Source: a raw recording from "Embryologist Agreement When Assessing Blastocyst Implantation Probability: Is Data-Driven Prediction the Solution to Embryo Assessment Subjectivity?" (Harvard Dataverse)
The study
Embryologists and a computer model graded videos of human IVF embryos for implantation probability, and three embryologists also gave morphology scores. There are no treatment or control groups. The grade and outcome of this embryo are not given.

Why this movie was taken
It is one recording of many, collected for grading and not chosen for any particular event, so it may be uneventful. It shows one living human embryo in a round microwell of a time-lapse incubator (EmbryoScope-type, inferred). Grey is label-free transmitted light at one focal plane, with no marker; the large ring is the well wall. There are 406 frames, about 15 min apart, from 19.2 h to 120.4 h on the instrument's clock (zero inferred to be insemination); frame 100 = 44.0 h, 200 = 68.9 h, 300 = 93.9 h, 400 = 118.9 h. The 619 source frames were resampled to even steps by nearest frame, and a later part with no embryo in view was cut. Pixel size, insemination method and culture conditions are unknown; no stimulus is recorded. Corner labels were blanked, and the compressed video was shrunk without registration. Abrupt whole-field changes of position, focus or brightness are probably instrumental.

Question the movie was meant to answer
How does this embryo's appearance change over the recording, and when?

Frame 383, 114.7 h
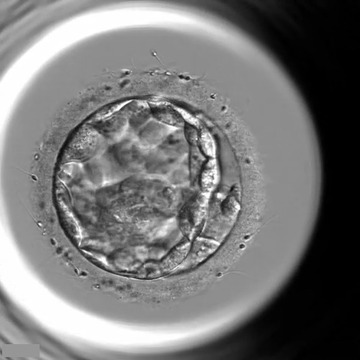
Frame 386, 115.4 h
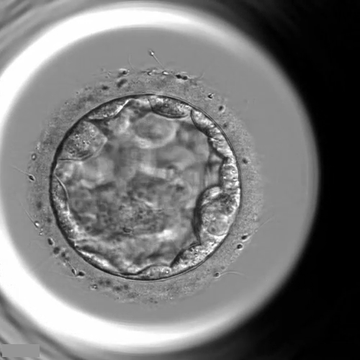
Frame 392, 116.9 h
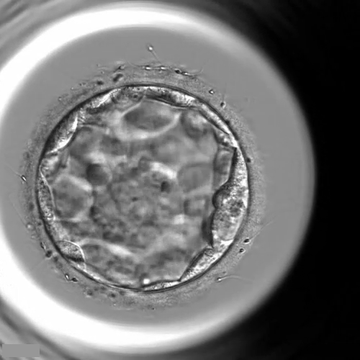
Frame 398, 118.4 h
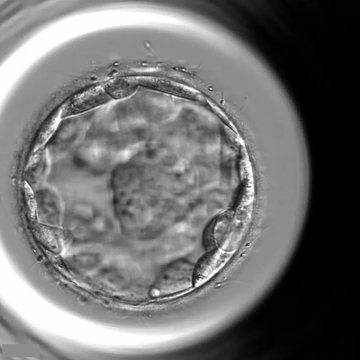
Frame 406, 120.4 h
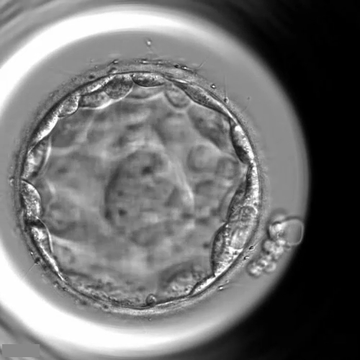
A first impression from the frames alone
A beaded, blebbing cluster appears outside the zona next to the trapped body. Seen: material absent in earlier frames appears at 119.2 h and by 120.4 h is a beaded granular chain with a large clear bleb, on the flank where the pale body lies. The body flattens over the same period. Inference: blastocoel pressure may be squeezing the trapped body, rather than healthy trophectoderm, through a local opening, so an excluded cell could be the first material expelled. A trophectoderm bleb, or debris drifting or rising into focus, remains possible; no opening is resolved.

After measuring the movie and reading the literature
Bubbles appear outside an expanded embryo's shell
In the last six frames of one recording, a chain of bubbles appears outside the shell of an expanded human embryo; it may be cell material squeezed through a tiny hole, but no hole is seen and nothing shows that the trapped cell is its source.

The claim that a pore delivers embryo material lacks its main test: no neck is resolved, and other focal planes, later frames with the embryo and labels are unavailable. Motion with the zona, which attachment predicts, held in only 1 of 3 frame pairs.

What is seen is clear. In 6 of 6 final frames, 401-406, new material lies outside the zona beside the trapped body. It starts as a blurred patch and becomes a beaded chain with a clear bleb. Its area rises from near 0 to about 1200 px by one measure, levelling at 404, or 1700 px by another, still rising.

The trapped body does flatten as the cluster appears, from about 990 to 665 px in projection. That timing favours it as a source. Against it, the cluster gain ends 3.7-5.2 times larger than the loss, the body keeps its outline, and its area is unchanged from 404 to 406. The embryo grew from about 94 to 121 px radius between 384 and 400, which could flatten the body without expulsion; it was also flat earlier with nothing outside. The outlines are by hand and one plane gives no volume.

One of 3 other movies shows a similar event. In OPHM_1488 a beaded chain and clear bleb enlarge during expansion. But that bleb sits on a particle present since frame 1 and does not shrink when the embryo collapses. Of four outside sites there, two followed the collapse and re-expansion and two did not. BWMX_26 and JRHE_458 showed none by eye, a weak negative.

Herniation of cell material through a small hole, most likely trophectoderm, is my preferred inference (0.65 including 0.20 for the trapped body). Debris coming into focus is a serious rival (0.20): the first frames are blurred, the image sharpens at 405, and brightness outside the zona drifts from about 394.

Single-plane imaging could turn material from another depth into a sudden appearance. Resampling 619 source frames to 406, including removal of the tail, could make growth look more abrupt. Shrinking and compression could hide a neck. None readily creates the cluster itself.

The record does not mention it and the source paper was not found. The nearest opened paper names multiple small hatching points in mouse. What remains new is one human case of beaded material beside a trapped body, with its source unknown.

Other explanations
(1) Trapped body is the source (0.20, inside the 0.65): for, same flank and its projected area falls about a third in the frames when the cluster appears; against, cluster gain is 3.7-5.2 times the loss by 406, the body stays outlined with unchanged area at 404-406, and expansion alone flattens it, as at frames 330-358 with nothing outside (by eye). One plane gives no volumes and blebs can swell, so it is not excluded. (2) Debris drifting or rising into focus (0.20): for, first frames are defocused, it sharpens at 405, motion did not match the zona in 2 of 3 pairs, and brightness outside the zona already changes gradually from about 394 to 400 (+2 to -7.5 grey levels in one patch); against, enlargement in successive frames and a new clear bleb. (3) Swelling of a corona/cumulus remnant or zona-bound particle (0.13): for, the OPHM particle and the faint speck here; against, no remnant cell seen here before 401. (4) Splice or compression artefact (0.02): against, six consistent frames.

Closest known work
Nearest: PMC5383253 (opened, passages), mouse time-lapse: openings of 25 um or less give 8-shaped hatching, and embryos with multiple small-diameter hatching points are shown in a schematic and excluded. Same: emergence through small openings. Differs: mouse, an opening is seen; the passages read describe no beaded blebs or trapped cell. PMC9883889 (opened, passages): excluded or extruded cells in 153 of 281 human morulae, zonae laser-opened on day 3; no first expulsion of such a cell in passages read. PMC8356461 (opened, passages): human blastocysts leave expelled debris inside the zona after hatching, the opposite outcome. PMC7813684 (opened, passages): over 42% of expanded bovine blastocysts have perivitelline cells or fragments; no passage through the zona described there. PMC8967278 (opened, passages): trophectoderm pushed out by injected medium. Left as new: only one human case of a beaded cluster beside a trapped body. That trophectoderm can bleb through the human zona is recalled, not verified in an opened paper.

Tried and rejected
Automatic matching of landmarks over 386-395 failed (low scores, jumps); the area values at 391-394 (870-1108 px in one measure) were dropped as misplaced regions. The zona-locked motion claim was dropped after counting all three pairs. The gradual darkening outside the zona from 394 could be earlier defocused material or zona movement past the patch; undecided. A tether during the collapse at 383 was sought: a pointed cell end lies nearby, no strand through the zona. The annulus metric in BWMX_26 (right side up to 791 px late) and JRHE_458 (about 1000-1500 px) probably caught zona or wall and is not usable as a negative. Ten searches found no direct description.

